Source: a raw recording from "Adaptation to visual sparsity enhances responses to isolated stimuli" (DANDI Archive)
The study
The authors image genetically targeted neurons of the motion-vision pathways in the optic lobe of living, head-fixed Drosophila viewing light and dark patterns. They ask how ON (brightening) and OFF (darkening) pathway neurons adapt to stimulus sparsity, that is, whether contrast changes are rare and isolated or dense.

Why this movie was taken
It is one of many recordings, covering several cell types, collected to compare responses across stimuli. Here L1 lamina neurons, an input to the ON pathway, express GCaMP6f (brighter = more calcium) in a female 2-7 days old (listed genotype +;UASGC6f_L1(5a);+). One optic-lobe plane is shown. Top: fluorescence. Bottom: difference from each pixel's clip median (grey none, white brighter, black dimmer). The clip is one minute, starting 0.5 min into 15 min; clip time runs 0-59.69 s, 195 frames, each averaging 4 raw frames (about 0.31 s, using the stated 13 frames/s; the file also lists 3). Background was subtracted, images smoothed and contrast fixed. Stimulus identity and times, scale and orientation are not recorded, and the bright bands are not labelled. Speckle is photon noise; paired black and white edges may be tissue motion; faint stripes may be stray stimulus light. Bleaching was not corrected.

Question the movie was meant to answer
Does calcium in L1 neurons change during visual stimulation, and if so where, when and in which direction?

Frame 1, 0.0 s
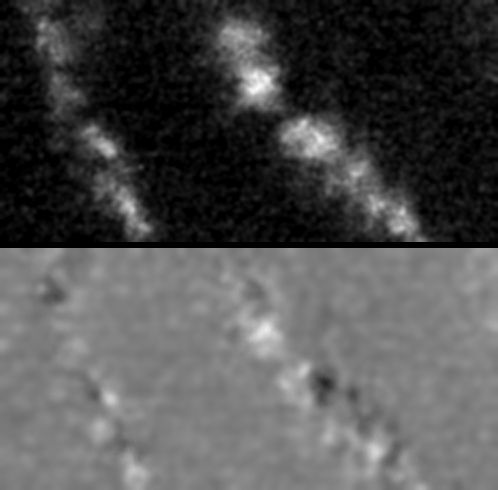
L1 neurons carry photoreceptor signals from the lamina into the medulla, one cell per visual column. In other work, R1-R6 photoreceptors release histamine, which opens chloride channels on L1, so brightening hyperpolarizes L1 and lowers its calcium, while darkening depolarizes it and raises calcium. L1 releases glutamate, which inhibits targets such as Mi1 and Tm3 through GluCl channels. This inverts the sign, so L1 feeds the ON pathway although it is itself excited by darkening. The experiment asks how L1 calcium follows light and dark patterns, and ultimately whether sparse and dense contrast changes are handled differently.

L1 axons arborize in medulla layers M1 and M5, so the two roughly parallel bands are probably these two tiers of terminals, and their swellings probably individual columns or small groups. Which band is which layer cannot be told here. Both tiers already hold GCaMP6f signal, stronger in the broader band, though expression and focus could contribute to that difference.

Against the clip median, one bright swelling in the stronger band is raised, possibly through higher calcium. Its neighbour is bright on one flank and dark on the other, as a slight tissue displacement would produce. One frame cannot establish a visual response.

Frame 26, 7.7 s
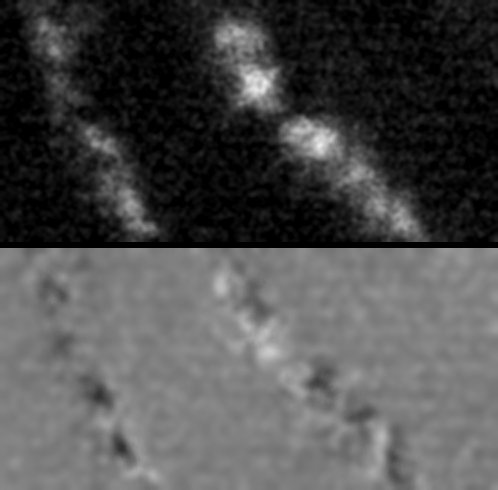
L1 terminals show no clear, shared calcium transient over these 7.7 s. A step to darkness across the visual field should depolarize many columns together, raising GCaMP6f fluorescence along both tiers, and a step to light should lower it; neither pattern appears. Sparse stimuli missing these columns, or responses shorter than the 0.3 s averages, could go unseen.

The swelling that began above the clip median stays raised, by about 14-23% over the first 3 s and a little less by 7.7 s. GCaMP6f usually decays within about a second, so one brief response would not last this long. Sustained calcium is possible, but so are slow focus drift and bleaching. Further along the stronger tier, terminals keep a bright flank beside a dark one, which fits a small tissue displacement better than neighbouring columns responding oppositely.

The weaker tier is mildly raised near 3 s, then sinks to about 10% below the median between 5 and 7 s and partly recovers by 7.7 s. Lower calcium there is possible, though movement or focus is at least as likely.

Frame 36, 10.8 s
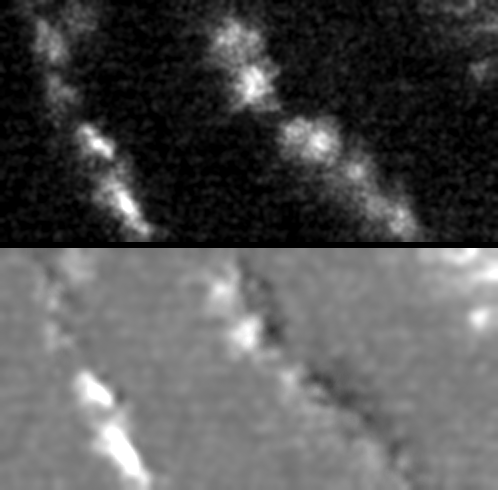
L1 terminals at one end of the weaker tier probably take up calcium by 10.8 s, as a dark edge or bar reaching their columns would cause. Two swellings there rise by about 70% within 0.3 s, with almost no dark partner. Just before, at 10.2-10.5 s, the matching half of the stronger tier gains a modest 8-16%, so the signal seems to pass from one set of columns to the next.

Structures beyond the stronger tier also brighten, from 10.2 s to a peak at 10.5-10.8 s. That could mean tissue carried into focus, but in another L1 fly of this dataset similar outer tissue brightens when the display lights up and the terminals dim, so it is a poor sign of refocusing. The sideways rocking is no larger now than in the preceding seconds.

If the tiers are M1 and M5 arbors, a given L1 cell should respond in both. An oblique plane could instead cut the tiers through columns viewing different places, which would explain the delay between them. Tilt remains possible; how the signal moves next will help.

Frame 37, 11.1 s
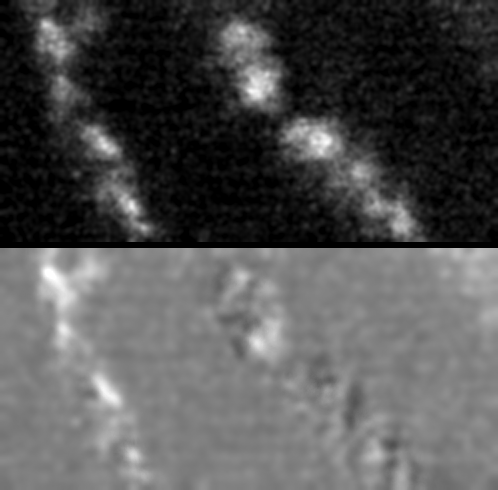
The calcium signal probably passes along the L1 terminals of the weaker tier, as a dark edge or bar crossing successive columns would cause. Within one 0.3 s frame the swelling that rose first drops from about 70% to about 20% above its earlier level, and its neighbour keeps about 50%, while the two swellings at the other end, and a faint process beside them, now surge by 65-100% with little dark partner.

So fast a fall is no argument against calcium here. In another L1 fly of this dataset, terminals lose a gain of similar size within one or two such frames when the display lights up, as renewed histamine release hyperpolarizes L1.

The stronger tier has lost its modest gain and shows mostly paired flanks. The structures beyond it fade by about half but are still visible. A tilting focal plane could also shift brightness along one tier, but it would have to leave the stronger tier, which lies between the two changing regions, almost unaltered.

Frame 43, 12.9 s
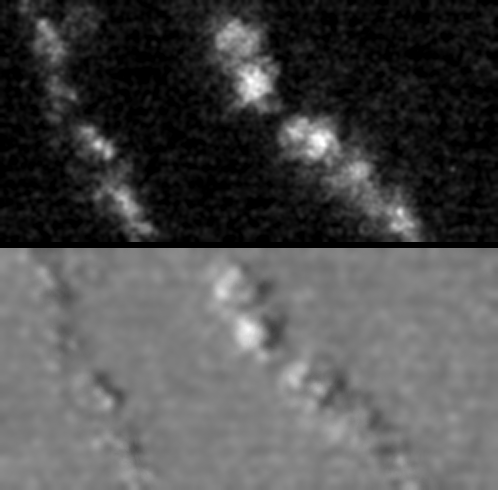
L1 terminals in the weaker tier lose their surge almost at once, as returning light would cause once a dark edge has passed. By 11.4 s the whole tier is within about 20% of its earlier level, and the end raised last is near the median. L1 terminals can shed calcium this fast when histamine returns, so the speed fits a visual response as well as it fits motion.

A second, smaller rise follows. From 11.7 to 12.0 s the three swellings away from the faint process stand 20-30% above their earlier level, then fade to near the median by about 12.6 s. A rebound from light-driven hyperpolarization, or another local dark feature, could produce it; a small focus shift cannot be excluded, because the stronger tier barely changes.

The structures beyond the stronger tier dim to near background by about 11.7-12 s. By 12.9 s terminals in both tiers are bright on the same flank and dark on the other, as shared sideways displacement would produce. The stronger tier's initially raised swelling is still partly raised, so slow drift, bleaching or sustained calcium remain open there.

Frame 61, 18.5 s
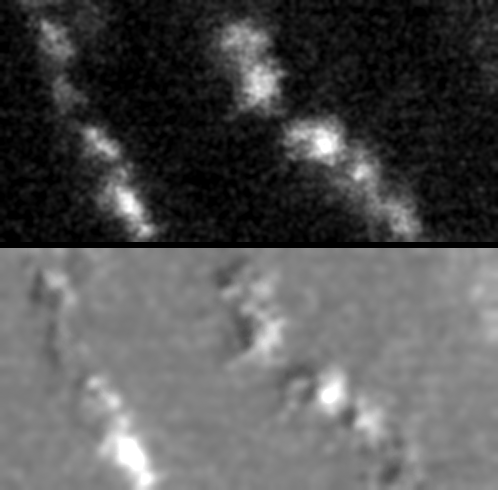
L1 terminals probably begin a second passage of calcium at 18.2-18.5 s, in the same order as the one near 10.8 s, as another dark edge crossing the columns would cause. Two swellings in the stronger tier's half away from the faint process rise by about 17% at 18.2 s. By 18.5 s the brightest swelling next to them has joined, and the weaker tier's end on that side flares by about 70%, its neighbour by about 35%, with almost no dark partner. The end beside the process is still unchanged.

Faint structures beyond the stronger tier reappear at 18.5 s, and the sideways shift in that frame is among the largest so far, so movement contributes to the stronger tier's paired flanks. It does not readily explain a repeated order across separate terminals.

Before this, from 12.9 to 17.5 s, the terminals mainly rock sideways, reversing flanks without a shared rise or fall. The initially raised swelling sinks slowly toward the median, which favours slow drift or bleaching over strong sustained calcium.

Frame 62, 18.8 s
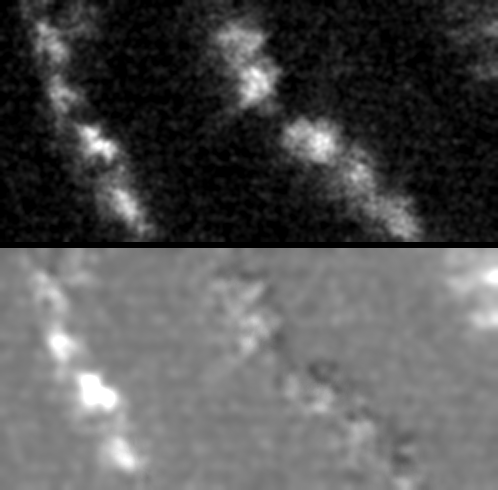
The calcium signal probably advances along the weaker tier's L1 terminals toward the faint process, as a dark edge moving over successive columns would cause. The first swelling falls from about 70% to about 40% above its earlier level, the two middle swellings surge to about 90-110% with almost no dark partner, and the one beside the process starts to rise.

The stronger tier fits the same passage, one step earlier: its end swelling, raised at 18.2 s, is already back to its usual level, and the brightest one, raised at 18.5 s, drops most of its gain. These rises are several times smaller than those in the weaker tier.

The tissue beyond the stronger tier brightens past its 18.5 s level. Tilt or depth change could do that, but the sideways shift has shrunk and the stronger tier's shape is unchanged, so refocusing is hard to reconcile with doubled fluorescence in only a few terminals. What the outer signal is cannot be told here; L1 neurites, other fluorescence or stray stimulus light are all possible.

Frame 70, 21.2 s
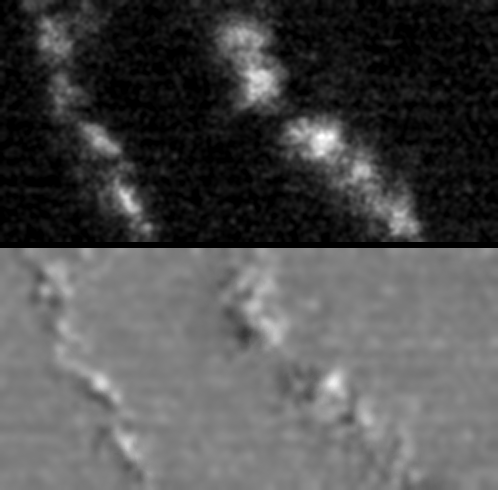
Calcium signals probably pass along the L1 terminals of the weaker tier, column by column, as a dark edge or bar crossing their receptive fields would cause. The rise began at one end at 18.5 s and spread to the middle swellings by 18.8 s. By 19.1 s it reaches the opposite end, where the last swelling stands about 90% above its earlier level and the faint process more than doubles, while the first and third swellings fall close to baseline and the one between the third and the end keeps about 40%. The stronger tier made its smaller rise earlier, at 18.2-18.5 s, and is now quiet.

The fast decay suits renewed light hyperpolarizing L1, although without stimulus times local tissue deformation remains possible.

The end swelling falls back at 19.4 s and the outer structures by 19.7 s. From 19.4 to 20.0 s the other three swellings rise modestly again, by about 20-35%, and decline over the next half second. This resembles the second rise at 11.7 s and may be a rebound after light. Afterwards both tiers mainly rock sideways, reversing flanks by 21.2 s.

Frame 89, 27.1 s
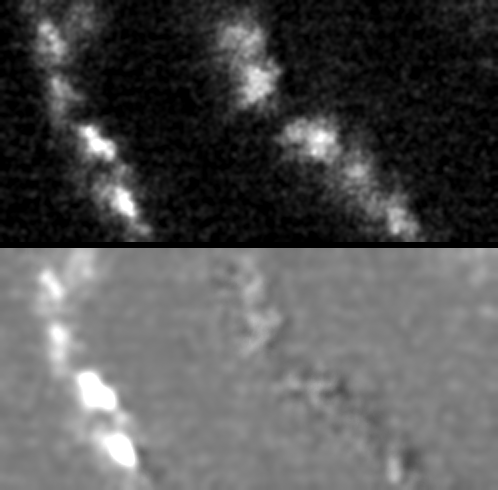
L1 terminals in the weaker tier probably take up calcium in sequence, this time starting beside the faint process, as a dark edge crossing the columns in the opposite direction would cause. Through 26.5 s both tiers mainly rock sideways, with flank pairs reversing and small dips in the weaker tier. At 26.8 s the swelling beside the process rises by about 80% and its neighbour by about 50%, the process itself more than doubles, and the far half of the tier is still near its usual level. By 27.1 s the next swelling peaks at about 120%, the far end rises by about 70%, and the first swelling is already falling. The gain comes with almost no dark partner and little change in shape or position.

The stronger tier shows only a weak, patchy mix so far, and tissue beyond it is just beginning to brighten, whereas in the two earlier passages both changed before or with the weaker tier. A reversed stimulus direction would reverse that order. So would an opposite tilt, but displacement in these frames is ordinary.

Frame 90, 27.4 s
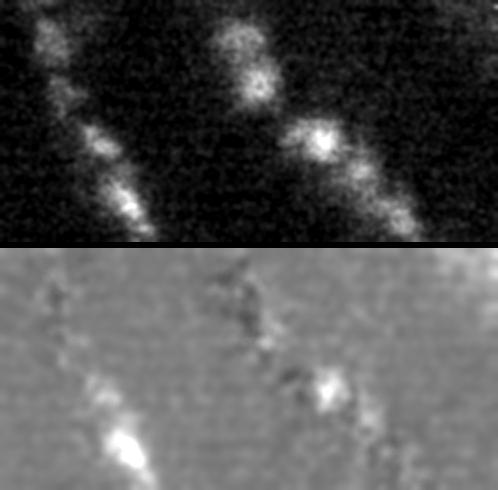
L1 terminals along the weaker tier probably lose calcium in sequence, away from the faint process, as a dark edge leaving their receptive fields would cause. The process and the swelling beside it, the first to rise, are at or below their usual level; the next keeps a trace, the one after that about 40%, and the far end is still about 75% above its earlier level.

The signal seems to move on into the stronger tier. Its brightest swelling and the one beside it now rise by 11-13%, on the side that led the tier's small rises in the earlier passages. A dark patch beside the brightest swelling and a shared shift of the terminals show that displacement contributes. Tissue beyond that tier brightens too, again late rather than early.

Columns cross the layers obliquely in this plane, so the stronger tier's far half may view places just beyond those of the weaker tier's far end, and a single edge would then reach them in turn. The complete loss in the first half fits renewed light hyperpolarizing L1; tilt through focus cannot be excluded.

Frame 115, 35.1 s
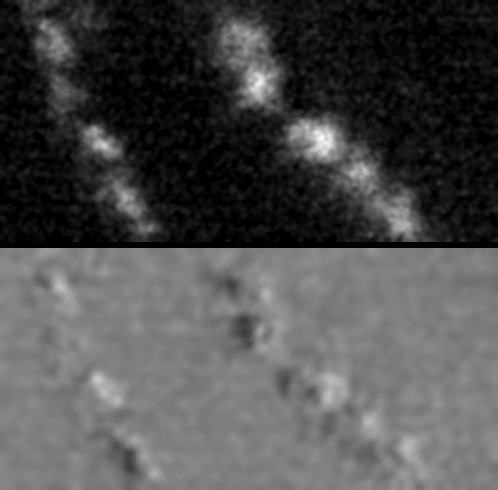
L1 terminals along the whole visible weaker tier rise together and stay raised from 29.2 to 31.7 s, very probably because the display goes dark. The gain peaks at about 45% and holds near 35%, and over the same frames the background grain drops by about a third and its stripes fade, as stray stimulus light would on switching off. In other work, L1 answers a darkening step with a transient and then a sustained rise that reports low luminance (PMC8967382). The faint process rises too, then declines; the stronger tier gains only about 3%, and tissue beyond it stays quiet.

When the grain returns at 32.0 s, the weaker tier falls from about 30% above to 5% below the median by 32.3 s, as light-driven histamine would cause. The process drops well below its usual level for about a second, although stray light could contribute. The tier then rebounds by 10-15% until about 33.5 s.

Earlier, at 27.7 s, the previous passage ended: the weaker tier's far end lost its gain, and the stronger tier's end swelling and the outer tissue peaked. By 35.1 s paired flanks dominate the stronger tier.

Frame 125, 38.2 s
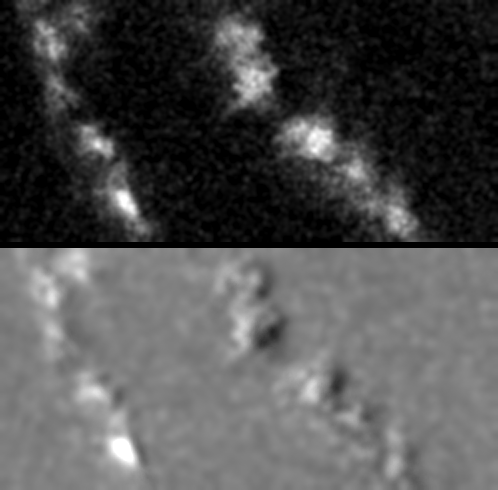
L1 terminals along the visible weaker tier probably take up calcium at 37.8 s, the fourth brief surge, as a dark edge crossing several columns would cause. In that frame all four swellings rise by 50-65% together, and the faint process doubles. By 38.2 s the signal is leaving: the swelling beside the process has lost half its gain and the two middle ones about 70%, while the one at the far end keeps nearly all of it and is now the brightest spot in the tier. This fading, away from the process, matches the passage at 27.1-27.4 s rather than the two before it.

Both tiers shift sideways at 38.2 s, but the weaker tier's gain far exceeds its thin dark edge, and tissue beyond the stronger tier is still quiet, so displacement or refocusing explains little of it.

The stronger tier mostly shows paired flanks. From 35.7 to 37.5 s neither tier has a sustained shared change. Background grain stays at its ordinary level at 37.8-38.2 s, unlike the long dark interval near 30 s, so this surge comes from something smaller than darkening of the whole display.

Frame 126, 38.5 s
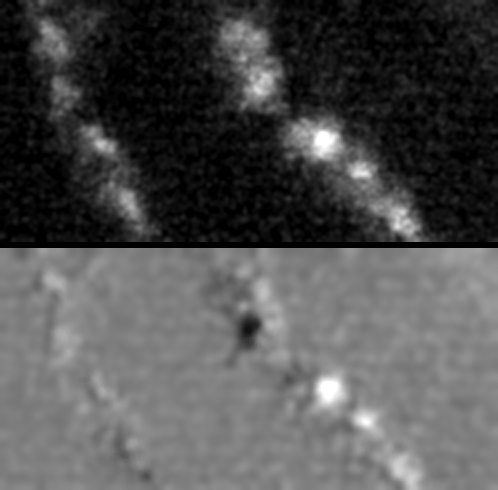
L1 calcium probably rises in part of the stronger tier as the weaker tier's signal leaves, as one dark edge reaching the two sets of columns in turn would cause. Three swellings in the stronger tier's half away from the faint process, including its brightest, now stand 11-13% above their earlier level with almost no dark partner. The other half shows a dark patch beside a faint bright flank, mostly displacement. The weaker tier drops to small residues within 0.3 s, and its brightest swelling loses nearly all its gain, a fall that L1 terminals can make when light returns.

This weaker-then-stronger order repeats that of 27.1-27.7 s and reverses that of 10.2-11.1 and 18.2-19.1 s, so the stimulus probably crosses in either of two directions. M1 and M5 arbors of the same cells should instead respond nearly together, which suggests that these parts of the two tiers belong to different columns. Both tiers also reverse their sideways shift, and tissue beyond the stronger tier starts to brighten, so an opposite tilt is still a possible, though less likely, cause.

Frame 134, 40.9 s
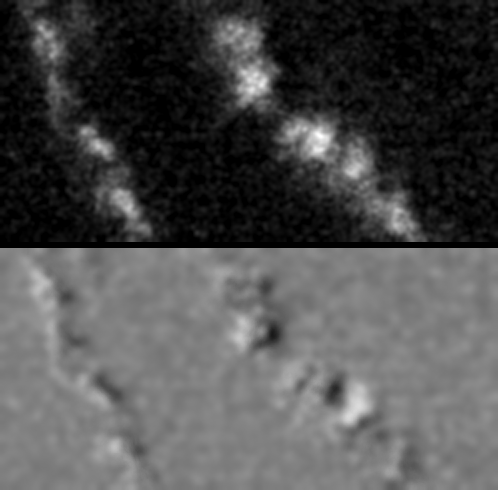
One L1 terminal swelling in the stronger tier, beside the brightest, probably holds raised calcium for about 1.5 s, as local darkening of its column would cause. It rises by 39.4 s, peaks near 18-20% at 39.7 s and declines to 40.9 s, although the tissue's sideways shift reverses between 40.6 and 40.9 s, so that displacement alone explains it poorly. A lasting local focus change could still do so.

The passage that lit the weaker tier at 37.8 s and the stronger tier at 38.5 s ends here: by 38.8 s the stronger tier's brightest swelling has lost most of its gain. The tissue beyond that tier peaks last, at 39.1 s, and fades by 39.7 s. Tilting through focus could carry brightness across the plane in this order, but the earlier passages in both directions make a moving edge likelier.

The weaker tier rises again by about 20% at 38.8-39.1 s and declines by 40.0 s, a second, smaller rise like those after the first two surges and perhaps a rebound after light. By 40.9 s it shows mostly displacement.

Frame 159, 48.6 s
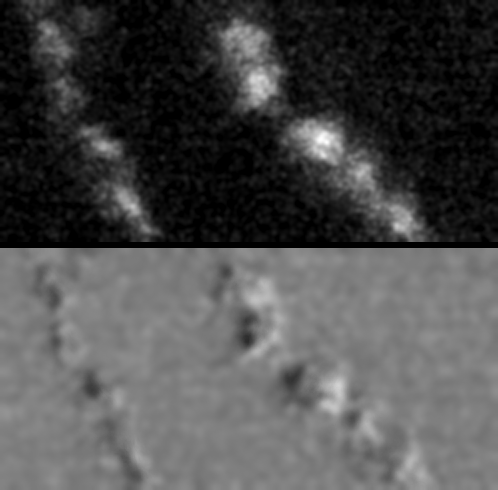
L1 terminals show no shared calcium rise between 40.9 and 48.6 s; the weaker tier never exceeds its median by more than about 5%, so no surge like that at 37.8 s occurs here. The stronger-tier swelling beside the brightest one loses most of its gain by 42.2 s and shows only paired flanks by 43.4 s, so any local calcium rise there has ended. Both tiers otherwise mainly rock sideways: the stronger tier's flank pairs reverse at 43.4 s, nearly vanish at 47.4 s and are clear again at 48.6 s.

One half of the weaker tier is mildly below the median from 43.4 to 46.2 s, its far end by about 10-19%, with little bright partner. Light hyperpolarizing L1 could lower calcium this way, but a small focus change or bleaching could too.

Background grain varies from frame to frame but never approaches the low level held near 30 s, so there is no sign that the whole display goes dark. That agrees with the absence of a tier-wide rise.

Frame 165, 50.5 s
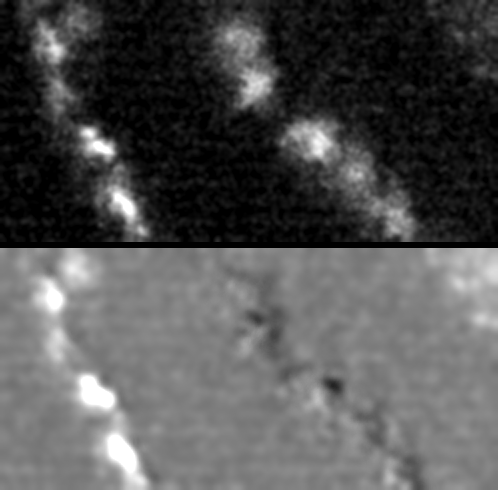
L1 terminals along the whole visible weaker tier flare at 50.5 s, probably because a dark edge brings calcium into successive columns. From 48.6 to 49.5 s both tiers mainly rock sideways. At 49.8 s tissue beyond the stronger tier brightens, and two swellings in that tier's half away from the faint process rise by 13-15%, with the brightest beside them up by 8%. By 50.2 s only the brightest is clearly raised, by about 10%, and the weaker tier's far end begins to rise. Then, within 0.3 s, all four weaker-tier swellings stand 50-90% above their earlier level, and the faint process doubles.

This stronger-to-weaker order repeats that of 10.2-11.1 and 18.2-19.1 s and reverses that of 27 and 38 s, as an edge moving back in the first direction would produce. A tilt could mimic it, but the sideways shift is ordinary and the stronger tier is only flat or slightly dim. M1 and M5 arbors of the same cells should rise nearly together, so the responding parts of the two tiers probably view different places.

Background grain stays normal, so the display as a whole does not darken.

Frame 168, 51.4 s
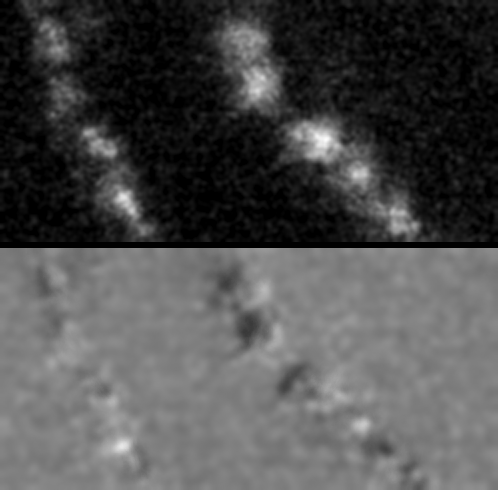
L1 terminals in the weaker tier lose nearly all of their flare within 0.3-0.6 s, leaving last beside the faint process, as a dark edge moving off in that direction would cause. By 50.8 s the far swelling is down to about 5% and its neighbour to about 20%, while the two toward the process keep about 30 and 50%, and the process keeps part of its gain. By 51.1 s that end has returned to its earlier level. Falls this fast occur in L1 terminals when light returns, so they need no tilt.

The order is opposite to that of 27.4 s, when the process end faded first, which matches the opposite order of onset. Tissue beyond the stronger tier fades over the same steps, so an opposite tilt is not excluded.

The stronger tier only rocks, its flank pairs reversing at 51.1 and again by 51.4 s. The far half of the weaker tier is slightly raised at 51.1-51.4 s, by about 15-20%, a weaker version of the second rise that followed earlier surges.

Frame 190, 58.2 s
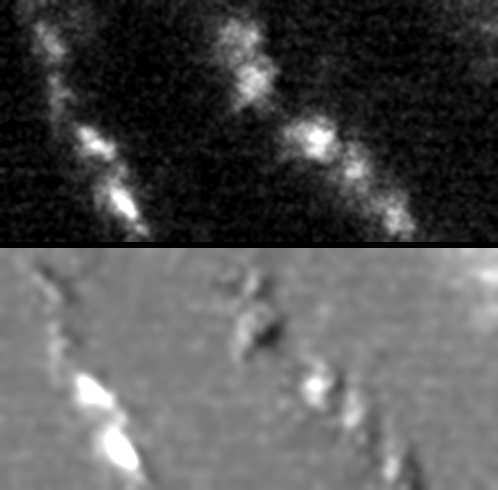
L1 terminals at the far end of the weaker tier flare again by 58.2 s, probably as a dark edge begins another crossing toward the faint process. The stronger tier leads: its end swelling gains about 13% at 57.5 s and the next one about 18% at 57.8 s, when the weaker tier's far end is already up by about 27%. By 58.2 s that end and its neighbour stand more than 80% above their earlier level, with almost no dark partner, the next swelling is starting to rise, and the one beside the process is unchanged. Tissue beyond the stronger tier brightens as well, as in every earlier crossing, so tilt remains a possible contributor.

From 51.7 to 56.9 s both tiers mainly rock sideways. Within the stronger tier, however, the brightest swelling stays partly raised from 53.5 s through reversals of that shift, while its neighbour toward the process end is often dim. These continue slow, opposite trends that have run through the whole minute, so drift in focus or position explains them better than sustained local calcium.

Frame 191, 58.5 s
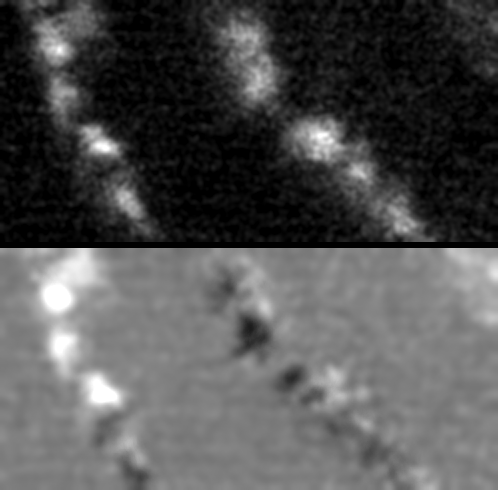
The calcium signal probably moves along the weaker tier's L1 terminals toward the faint process, as a dark edge crossing successive columns would cause. Within 0.3 s the swelling farthest from the process falls from about 85% above its earlier level to a small mix of bright and dark flanks. Its neighbour stays strongly raised, and the two swellings nearer the process surge by about 90-100%, together with the process itself, with almost no dark partner. The order is that of 18.5-19.1 s and opposes that of 26.8-27.4 s.

So complete a loss suits renewed light hyperpolarizing L1, which in another fly of this dataset clears a gain of this size within one or two frames.

The tiers shift sideways and the stronger tier's flanks reverse, but by no more than in frames without a surge, and that tier has already lost the small gain it showed at 57.5-57.8 s. Tissue beyond it stays bright, so some tilt cannot be ruled out. The stronger tier's brightest swelling loses its net gain, weakening the case for sustained calcium there.

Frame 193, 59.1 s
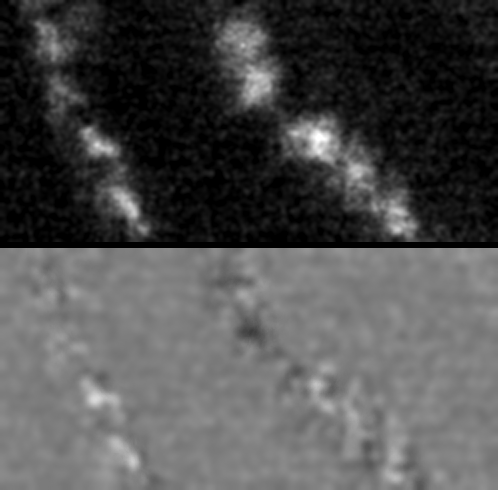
L1 terminals in the weaker tier lose most of their flare within 0.6 s, ending last beside the faint process, as a dark edge leaving successive columns would cause. By 58.8 s the two middle swellings fall from far above their earlier level to within about 15% of it, while the swelling and process at that end keep about half their gain and lose it by 59.1 s. Tissue beyond the stronger tier fades over the same two steps, so a settling tilt could contribute, but the order and speed match a visual passage.

The two swellings farthest from the process are modestly raised at 59.1 s, by about 20%, too little to separate rebound calcium from motion. One stronger-tier swelling stays dim, but recovers slightly, and its neighbours show small mixed changes.

Six such passages have now crossed the weaker tier, four toward the process and two away from it, and the stronger tier's small rises come before the first kind and after the second. That is what edges or bars moving in two opposite directions would produce, although the stimulus itself is not recorded.

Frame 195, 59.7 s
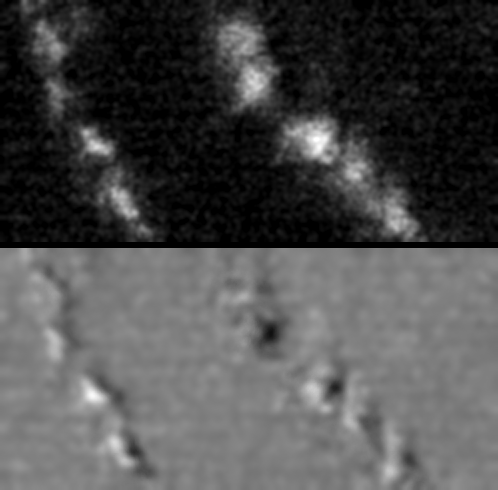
L1 terminals end the minute with no shared calcium rise or fall, as the tissue rocks sideways. At 59.4 s the stronger tier is mostly dark on the flank facing the weaker tier and bright on the other. By 59.7 s that pattern has reversed, and the weaker tier's terminals show the same pairing, as a common displacement would produce.

The two weaker-tier swellings farthest from the faint process are still slightly raised at 59.4 s, by about 5-20%. Their brightening at 59.7 s comes with dark flanks, so motion now explains it better than residual calcium.

One stronger-tier swelling stays dim throughout, its dark patch moving across it with the shift and ending without an equal bright partner. It has dimmed by about a fifth since the start of the minute, so focus drift or bleaching explains it better than a response to light.

The clip closes with six brief passages that look like L1 following moving dark edges, and one sustained rise during a probable dark interval. Stimulus times would be needed to confirm the first and to tie either to a particular pattern.

